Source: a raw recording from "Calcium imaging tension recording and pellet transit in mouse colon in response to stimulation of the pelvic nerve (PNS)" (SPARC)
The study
The authors ask how pelvic nerve stimulation affects colonic motility. Colons from adult mice of each sex were excised, flushed of contents and perfused in a dish with oxygenated Krebs-Ringer solution at 35 degrees. Different mice carry calcium sensors in cholinergic neurons, nitrergic neurons or interstitial cells of Cajal; other samples were used for tension recording or pellet transit.

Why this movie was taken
It is one of several recordings of the middle colon with GCaMP6f in nitrergic (nNOS) myenteric neurons, during a trial with pelvic nerve stimulation at 20 Hz for 10 s. Nobody selected it for what it shows, and it may be uneventful. Widefield, one panel; grey is GCaMP fluorescence, brighter when calcium rises, shown at gamma 0.8 with one contrast throughout. There are 479 frames, each the mean of 5 raw frames, covering about 120 s if 0.05 in the file name means seconds per raw frame (about 0.25 s per frame shown). Averaging blurs faster events. Stimulus onset is not clearly given, and the scale is uncertain. Movement and bleaching are not corrected, so tissue shift or focus change can alter brightness without a calcium change.

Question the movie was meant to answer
Do calcium signals in nitrergic myenteric neurons, or the position of the tissue, change during the recording with pelvic nerve stimulation, and if so when and where?

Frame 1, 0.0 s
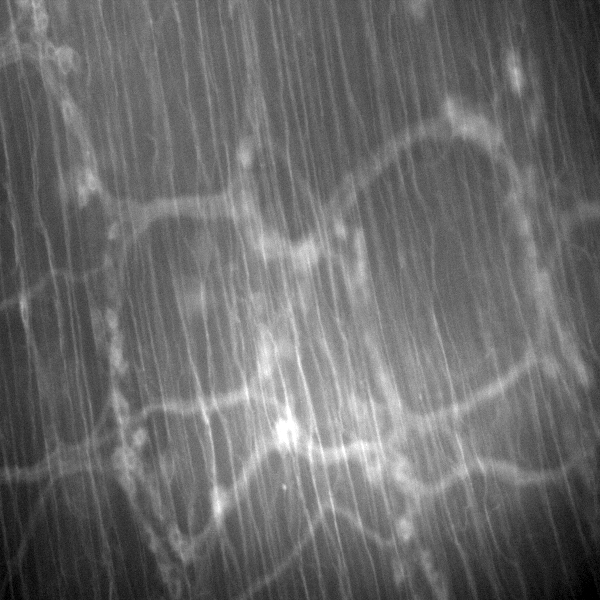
The nitrergic neurons form part of the myenteric plexus, a network between the two muscle layers of the colon wall. Here their cell bodies cluster in ganglia, joined by curving internodal strands into a wide mesh. The many fine parallel fibres crossing it are probably nitrergic motor axons running in the circular muscle, just out of the plane of the ganglia.

In the colon generally, these neurons include inhibitory motor neurons and descending interneurons. Their nitric oxide raises cGMP in smooth muscle and interstitial cells of Cajal, relaxing the muscle and restraining contraction until excitation overrides it. Pelvic nerve fibres carry parasympathetic drive into the plexus, largely through nicotinic synapses. The 20 Hz train tests whether that drive recruits nitrergic neurons, directly or through interneurons, and whether the wall then moves.

In this frame, GCaMP6f shows somata, strands and axons together. Several somata have dimmer centres, as expected when the sensor is kept out of the nucleus. One soma or tight cluster in a lower central ganglion far outshines its neighbours, but a single frame cannot separate high calcium from strong expression, overlap or better focus. The network looks intact and well spread, and this frame serves as the reference for later changes.

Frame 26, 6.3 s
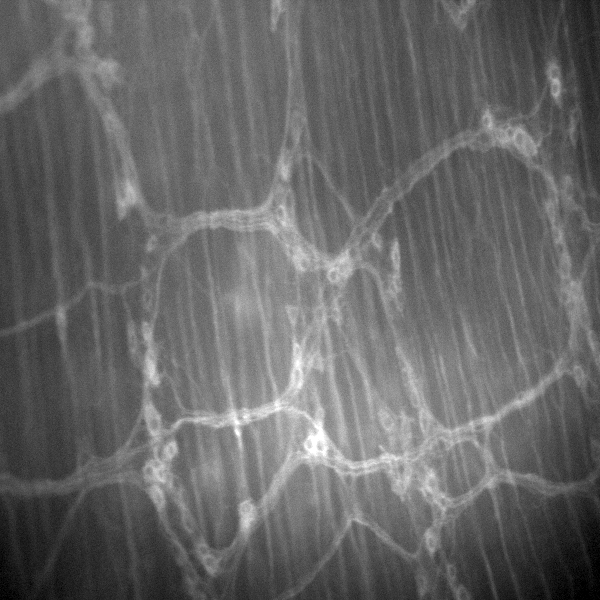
The colon wall slides as a sheet along roughly the gut's long axis, across the direction of the circular muscle fibres. It shifts slightly one way by 2 s, then moves steadily back past its starting position from 3 s on. The ganglia keep almost the same spacing, so this patch of wall is mostly carried along rather than shortening locally. Longitudinal muscle pulling elsewhere is a likely cause, but stimulus onset is unknown, so I cannot tie it to the pelvic nerve.

Between 2 and 3 s the focal plane also passes from the circular muscle axons to the myenteric ganglia, probably because of refocusing, though wall movement in depth could contribute. Somata now appear as rings around sensor-poor nuclei, and strands resolve into axon bundles. The brightest spot proves to be a tight cluster of somata, so overlap explains part of its earlier brightness. No neuron shows a calcium rise separable from this focus change.

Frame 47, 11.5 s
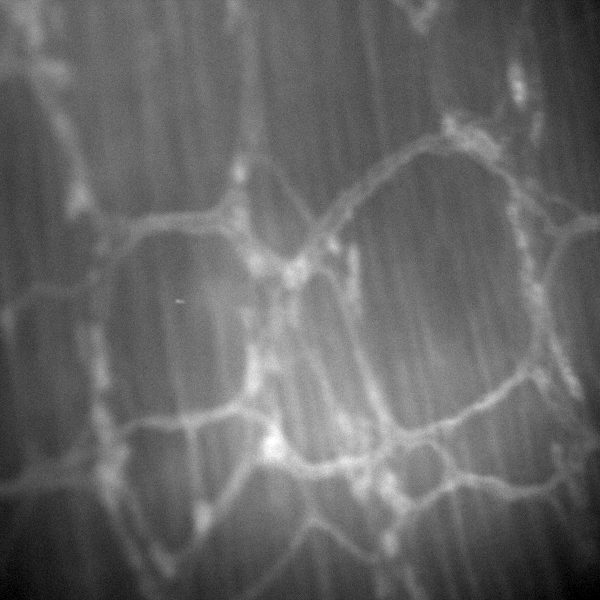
The colon wall begins a larger movement after a quiet spell. From 6.3 to about 9 s the plexus barely moves and stays sharp, and no soma, strand or muscle axon brightens visibly, so the nitrergic neurons show no detectable calcium rise in that baseline.

From about 9.8 s the wall leaves focus before it moves sideways. Between 10.5 and 11.5 s it slides quickly along the gut's long axis. Ganglia and circular muscle axons blur together, the axons more, so focus has probably passed to the longitudinal muscle or serosal side; refocusing cannot be excluded. One side of the patch stays sharper, suggesting that the wall tilts or bends. The ganglia also spread perhaps 2% along the long axis, hinting at slight stretch as muscle elsewhere pulls on this segment.

This could be the start of a contraction, evoked or spontaneous. The lost soma rings and smeared bright cluster reflect defocus, so they say nothing about calcium.

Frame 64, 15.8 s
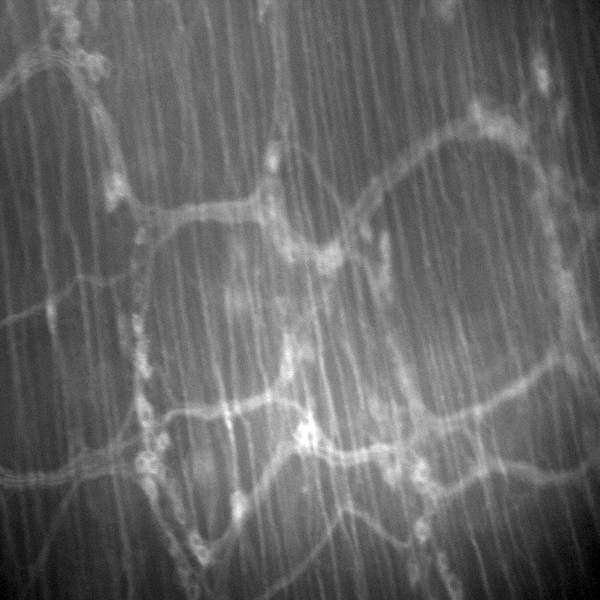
The colon wall returns to a nearly still, sharply focused state, then begins a second slide along the gut's long axis. By 12.3 s soma rings and axon bundles are clear again, confirming that the earlier loss of detail was defocus. The plexus then hardly shifts until about 13.6 s, after which it slides progressively faster.

During that slide, focus passes from the ganglia to the circular muscle's fine nitrergic axons. Somata stay clearest on the trailing side, so the wall is probably tilting as well as moving in depth. The ganglia also draw perhaps 2% closer along the long axis, suggesting that the earlier stretch is relaxing or that the longitudinal muscle is shortening slightly.

Between 12.3 and 13.6 s, the bright somata and neighbouring strands may brighten slightly with little sideways movement. This is a candidate calcium rise, but the drifting focus could also produce it. The axons' later prominence is mostly focus, so neither nitrergic recruitment nor a pelvic nerve response is established.

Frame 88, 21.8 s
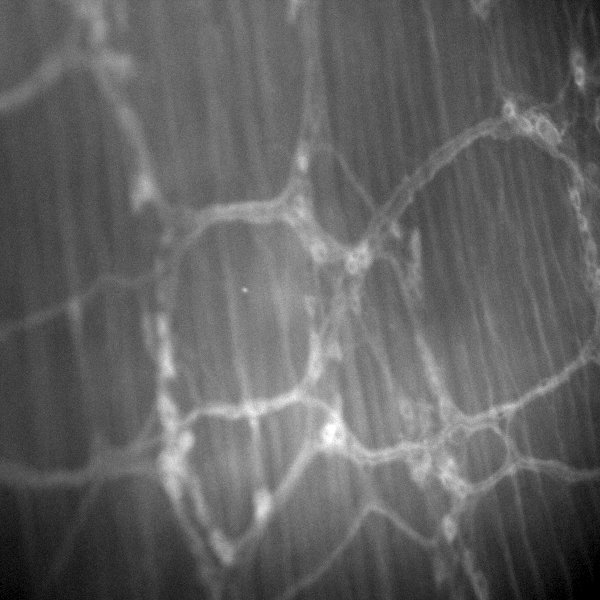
The colon wall's slide along the gut's long axis slows, and from about 17.8 s the plexus almost stops moving sideways while its depth keeps changing. The focal plane passes from the circular muscle axons into the ganglia. Soma rings and axon bundles are sharpest at 18.8 to 19.8 s, then blur on one side by 21.8 s while the opposite side's ganglia come into focus. This order suggests a sloping wall moving in depth, or refocusing through it, so the earlier one-sided sharpness need not mean it was actively tilting.

Between 15.8 and 21.8 s the ganglia also spread by roughly 2% along the long axis, with little change across it. That fits slight longitudinal relaxation or stretch by muscle elsewhere, though slope could contribute.

During the near-still spell no soma or strand flares independently of its neighbours, and the bright cluster simply resolves into separate somata. Nitrergic recruitment therefore remains undetected, although small or brief calcium rises could be masked by the focus change.

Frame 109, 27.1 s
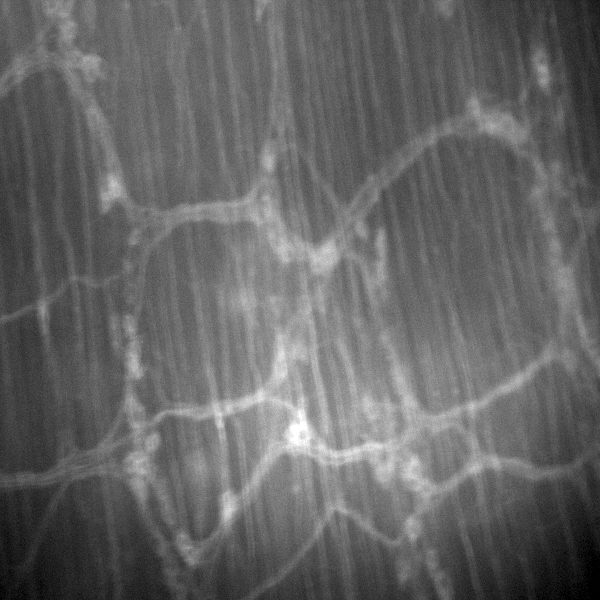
The colon wall moves in two steps along the gut's long axis, carried almost as a unit. It slides until about 24.6 s, pauses until 26.1 s, then slides the same way again as it loses focus. The ganglia keep nearly the same spacing, with perhaps 1% shortening along the long axis, so pull from longitudinal muscle elsewhere remains more likely than strong local contraction.

Focus passes from the ganglia into the circular muscle axons, so soma rings and then fine axons sharpen in turn; by 27.1 s most of both are blurred. Faint hazy patches in the mesh gaps move with the wall and could be deeper submucosal neurons out of focus.

The pause gives the most useful test so far, because position and focus both hold. The somata of the neighbouring ganglia and the brightest axon stay steady, so none of them shows a clear calcium rise there. The bright cluster also looks steady, but it sits at the top of the display range, so a rise in it could be hidden. The axons' earlier brightening mostly reflects focus, and the renewed slide begins without a visible nitrergic signal before it.

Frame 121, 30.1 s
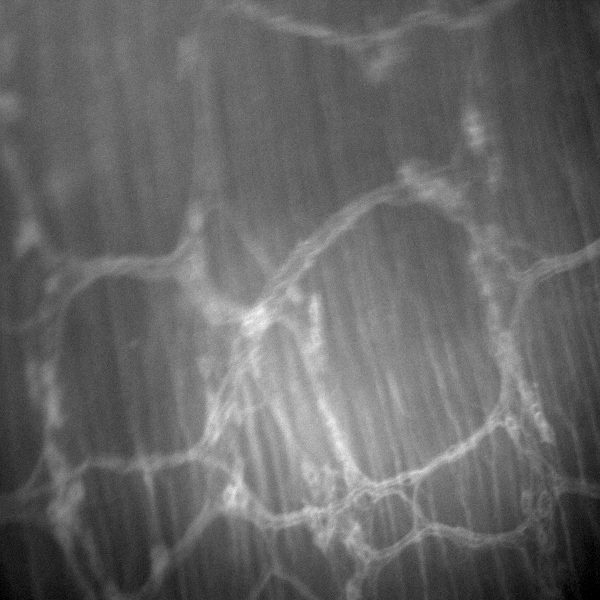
The colon wall changes how it moves: the slide along the gut's long axis continues until about 28.6 s, then the plexus is also drawn along the circular muscle axis, increasingly fast. By 30.1 s the two displacements are similar. This is the first clear circumferential movement, and the mesh distorts with it, spreading roughly 5% along the long axis and shearing slightly. The circular axis shows no obvious shortening, so this patch is probably being pulled by muscle contracting elsewhere, though a steeper wall slope could contribute to the distortion. Without a stimulus time, pelvic nerve drive remains only a possibility.

The wall also tilts or bends in depth: ganglia on one side regain soma rings while the opposite side blurs. An axon bundle between the central ganglia becomes clear as focus changes.

No nitrergic soma flares before the turn. The bright cluster dims afterwards, but defocus and movement toward the dimmer edge could explain that without a calcium fall.

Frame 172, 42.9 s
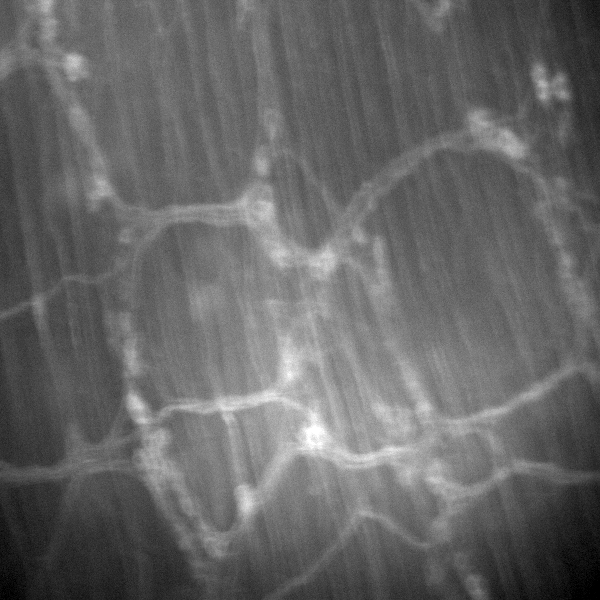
Nitrergic neurons now switch on one by one while the colon wall twists and reverses. From about 38.7 s two small somata, barely visible before, brighten over 1 to 2 s beside an existing pair on the outer side of the large mesh loop, and stay bright to 42.9 s. Near 42 to 43 s they shine almost twice as brightly as they did in the same part of the field near 7 s, although focus is worse. The nearby ganglion and the older pair do not gain comparably, so this is a convincing calcium rise. A soma beside the opposite ganglion is also unusually bright when it enters view at 40.9 s.

The wall slides the earlier way until about 35.5 s, then returns past its 30.1 s position, fastest after 40.7 s. A second quick pulse along the circular axis comes at about 34 s. Between 31 and 39 s the patch shears, its muscle fibres visibly slanting more, and the circular axis shortens by a few percent at 34 to 37 s. Local muscle is therefore probably beginning to act, not just carrying this patch. By 42.9 s most of that distortion has gone.

The bright cluster looks strong at 42.9 s, but no stronger than when it lay there before, so position explains it. In other recordings some nitrergic neurons switch on around neurogenic contractions (PMC11937701), which fits, but stimulus timing is unknown.

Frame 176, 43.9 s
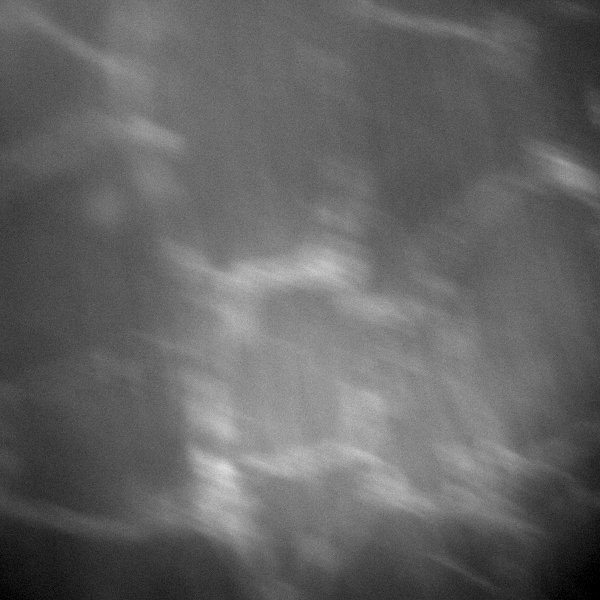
The colon wall goes from a steady slide to an abrupt jerk, the fastest movement so far. It is still drifting along the long axis at 43.2 s, then is drawn increasingly along the circular axis by 43.7 s and lurches along both by 43.9 s. Ganglia and strands smear along their path because the wall moves appreciably within each averaged frame. Focus passes from the ganglia to the circular muscle axons at 43.4 s, then both blur, so the wall probably also shifts in depth.

The main ganglia keep roughly the same spacing, so this patch is mostly being carried at first. Strong contraction of muscle nearby is a likely cause, but whether it is evoked or spontaneous, or even a mechanical disturbance of the dish, cannot be told from this jerk alone.

The two newly bright somata are still bright at 43.2 to 43.4 s, as is the soma beside the opposite ganglion, so their calcium rise came some 5 s before the jerk rather than being caused by it. The bright cluster fades as focus and smear worsen, which says nothing about its calcium, and the axons' brief prominence is mainly focus. Nitrergic activity cannot be read during the jerk itself.

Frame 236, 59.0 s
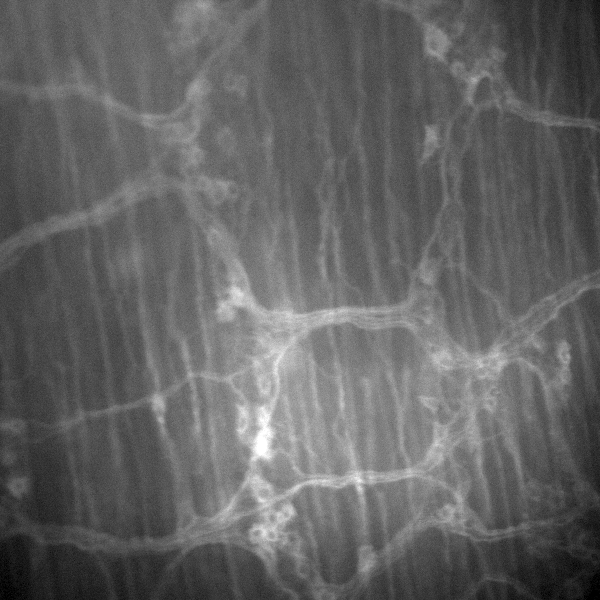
The circular muscle in this patch contracts strongly and stays short. The jerk goes on past 43.9 s, fastest near 44.2 s, and by about 47 s has thrown the plexus roughly two fifths of the field along the long axis. If 1.117 in the file name is micrometres per pixel, the total displacement is near 300 micrometres, like the neurogenic contractions in PMC11937701. The plexus then creeps back, covering about 40% of the return by 59.0 s.

Meanwhile the central strands draw about 15% closer along the circular axis. Long-axis spacing dips by a few percent until 47 s, then grows to about 17% above its 42.9 s value. Shortening one way with lengthening the other is what local circular contraction should do, and wall slope alone would not readily produce both.

The jerk brings new ganglia into view and a chain of somata to the better-lit centre; this chain is not the cluster that was brightest earlier. One soma in it is slightly brighter at 49 to 51.5 s than in earlier sharp frames, then loses more than half its contrast by 59.0 s while its neighbours keep theirs. The soma already bright at 42.9 s, lying in evenly lit tissue, stays bright to about 50 s, then fades below its earlier level. Both resolve as rings while fading, so calcium probably falls in these neurons. That resembles the transient or shut-off responses of nitrergic neurons in PMC11937701. The strand neuron's shine follows the better light.

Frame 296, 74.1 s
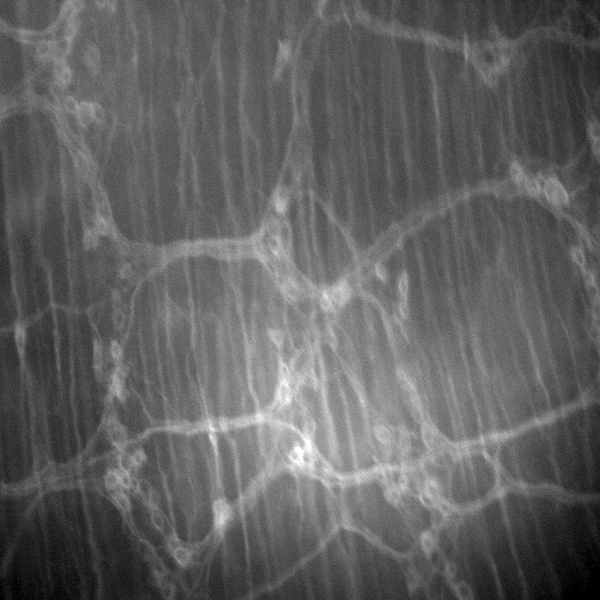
The circular muscle holds its contraction, then starts to relax. The central strands draw slightly closer still until about 68 s, when they sit about 18% nearer along the circular axis than at 42.9 s; from 70 s they separate again, ending about 8% wider apart than at 59.0 s. The ganglia draw about 6 to 8% closer along the long axis over the same interval, so the patch recoils toward its earlier shape. Relaxing circular muscle explains both changes, without needing longitudinal contraction.

The wall meanwhile slides back along the gut's long axis in uneven steps, mainly between 61.5 and 64 s and between 66.5 and 69 s, then slows and creeps back slightly by 74.1 s. Its circular displacement, held since the jerk, also unwinds from about 66.5 s.

The soma chain that was brightest at 59.0 s dims as it leaves the better-lit centre, while the original bright cluster returns there and becomes brightest, so this exchange reflects position. The two somata that had faded by 59.0 s stay faint even when their rings are sharp near 72 s, so their calcium probably remains low as the contraction ends. Circular muscle axons sharpen, then soften, as expected from focus. Stimulus timing is still needed to link any of this to pelvic nerve drive.

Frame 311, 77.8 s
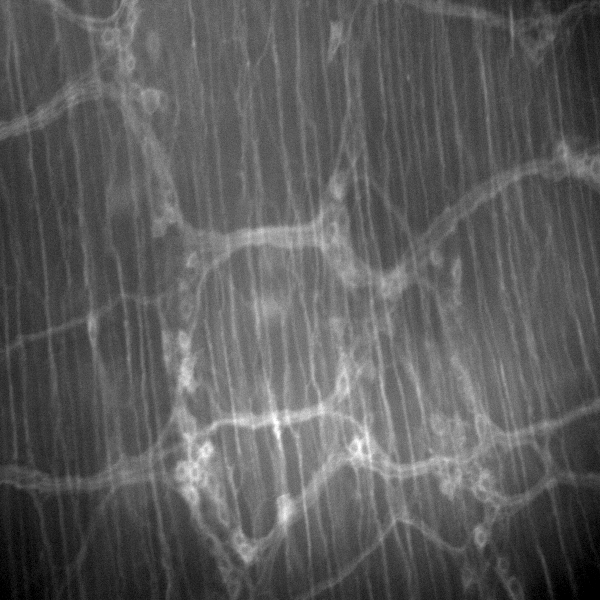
The circular muscle goes on relaxing while the colon wall slides along the gut's long axis. Ganglia end roughly 4 to 5% closer along the long axis, while the central strands sit about 3 to 4% farther apart circularly. This continues the return from the contracted shape, so circular relaxation with longitudinal recoil is the simplest reading; longitudinal muscle shortening could add to it.

The plexus moves quickly from 74.1 to 74.8 s, nearly pauses until 75.8 s, then moves the same way more slowly, drifting a little along the circular axis. One side travels farther than the other, as expected while the patch is still changing length.

Focus passes from the ganglia, whose soma rings are clear at 74.8 to 75.3 s, into the circular muscle axons, which are sharp by 77.8 s. Hazy patches in the mesh gaps strengthen along with the axons, supporting a deeper, probably submucosal, origin.

The brightest cluster stays bright during the pause, then softens. A neighbouring ganglion brightens as it nears the better-lit centre, and the axons brighten as they sharpen, so neither shows clear nitrergic recruitment or a pelvic nerve response.

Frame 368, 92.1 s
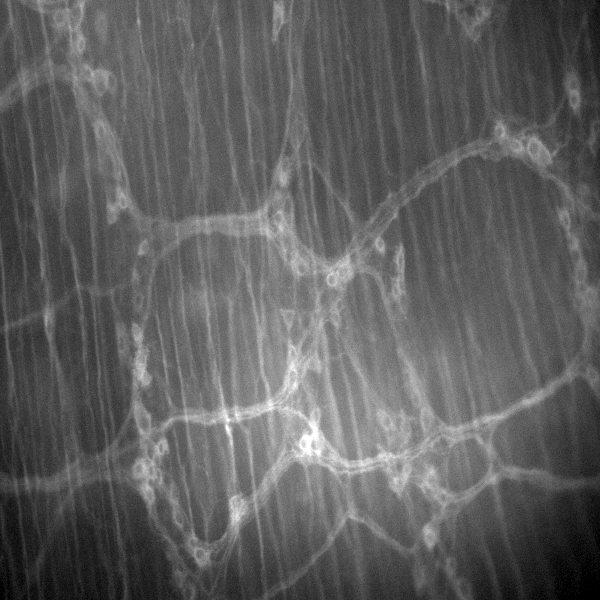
The colon wall reverses direction as its shape nears recovery. It slides one way along the gut's long axis until about 82.6 s, then goes back well past its 77.8 s position, fastest between 87.4 and 89.9 s and more slowly after that. By 92.1 s the plexus is about 4% longer along the circular axis, most of that gained by 82.6 s, while the ganglia sit 3 to 4% closer along the long axis. The circular muscle is thus completing its relaxation, now within about 3% of its baseline length. Long-axis spacing rises and falls with the slides, so longitudinal pull also contributes.

Focus returns to the circular muscle axons at 82.6 s and to the soma rings at 84.9 s, then almost everything blurs at 87.4 s just before the fastest slide. The wall probably lifts or sinks, or the focus is adjusted, so activity cannot be read then.

The lower ganglion that brightens by 82.6 s dims after being carried away from the better-lit centre, while the original bright cluster becomes brightest on arriving there, so position explains that exchange. By 92.1 s the two somata that had faded during the contraction are back near their early brightness relative to their surroundings, which suggests that their calcium returns as the wall relaxes. A pelvic nerve link is not established.

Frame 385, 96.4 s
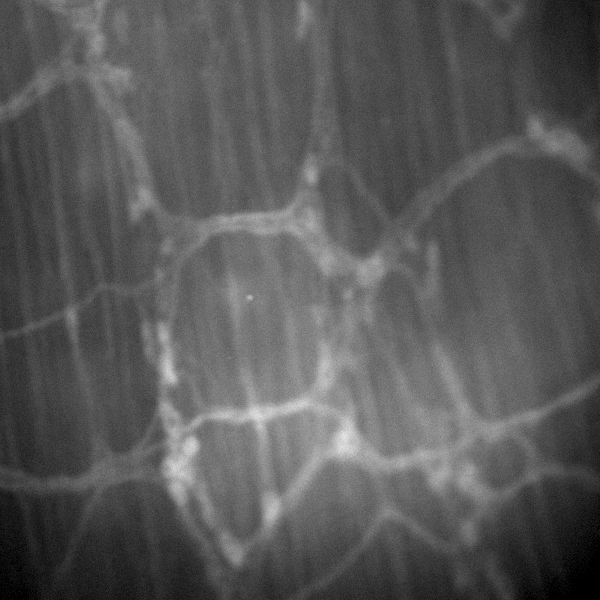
The colon wall pauses, then begins another slide along the gut's long axis while moving out of focus in depth. The plexus barely shifts until 92.9 s, creeps from 93.6 s, and is faster by 95.6 to 96.4 s. The lower ganglia travel farther than those at the upper left, and long-axis spacing grows by about 3% with little circular change, so the patch is mostly carried, with slight stretch and shear. Uneven pull from muscle elsewhere, or its relaxation, would fit.

The circular muscle axons blur first, by 94.4 s, and the soma rings follow, until none is resolved at 96.4 s. A small speck that travels with the wall sharpens meanwhile, so the focal plane has probably moved toward the longitudinal muscle and serosal side, by wall movement or refocusing.

Nearby axons and somata stay steady during the sharp pause, giving no visible nitrergic calcium rise before the slide; the bright cluster looks steady too, but is too close to the top of the display range to be a strong test. Later fading follows defocus and cannot be read as a calcium fall.

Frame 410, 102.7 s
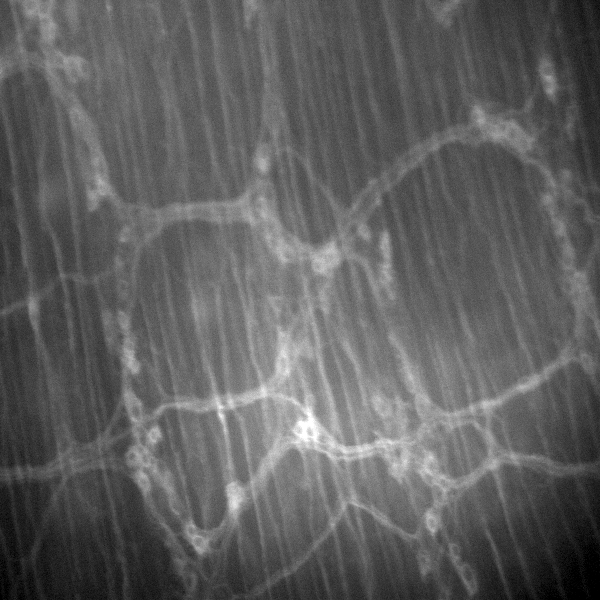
The colon wall finishes its slide along the gut's long axis, pauses, then reverses. The plexus travels the earlier way until about 98.4 s, holds until 99.4 s, then returns past its 96.4 s position by 102.7 s. Long-axis spacing grows slightly to 98.4 s, then falls, leaving the ganglia about 2 to 3% closer than at 96.4 s, while the circular axis hardly changes. Uneven longitudinal pull or recoil with mild local shortening would fit, though wall slope could contribute.

Ganglia blur almost completely at 97.4 s, yet soma rings and axon bundles are crisp at 98.4 s. That fast recovery suggests refocusing, though wall movement in depth could do it. The circular muscle axons sharpen afterwards.

No soma flares alone during the pause. During the reversal, one lower cluster dims while its neighbour brightens strongly together with the adjoining strand. As before, one leaves the better-lit centre while the other enters it, so position is the likelier cause. A calcium rise or pelvic nerve response remains unproven.

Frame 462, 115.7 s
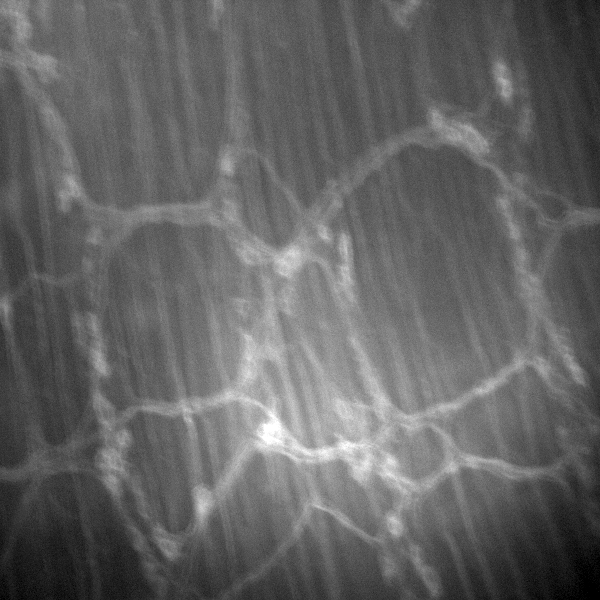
The colon wall swings back and forth along the gut's long axis. It drifts slightly one way until 104.9 s, returns past its 102.7 s position by 109.2 s, then slides steadily in the original direction through 115.7 s. Circumferential displacement stays small. After 109.2 s the widest-spaced ganglia draw about 4 to 5% closer along the long axis, mostly by 113.5 s, while the central strands keep their circular spacing. Mild longitudinal muscle shortening plus pull from elsewhere would fit, though slope could contribute.

Focus swings between the circular muscle axons, sharpest at 104.9 and 113.5 s, and the ganglia, clearest at 106.9 and 111.5 s, through wall movement in depth or refocusing.

The swing provides a useful control: at 111.5 s the tissue is back almost exactly where it was at 102.7 s, and the strand, brightest axon and neighbouring somata look similarly bright. This argues against a lasting calcium change in them and supports position and focus as causes of the intervening differences. The bright cluster looks unchanged too, but its brightest parts reach the top of the display range, so only a fall would be seen reliably. A brief calcium rise could still be missed, and no pelvic nerve response is identifiable.

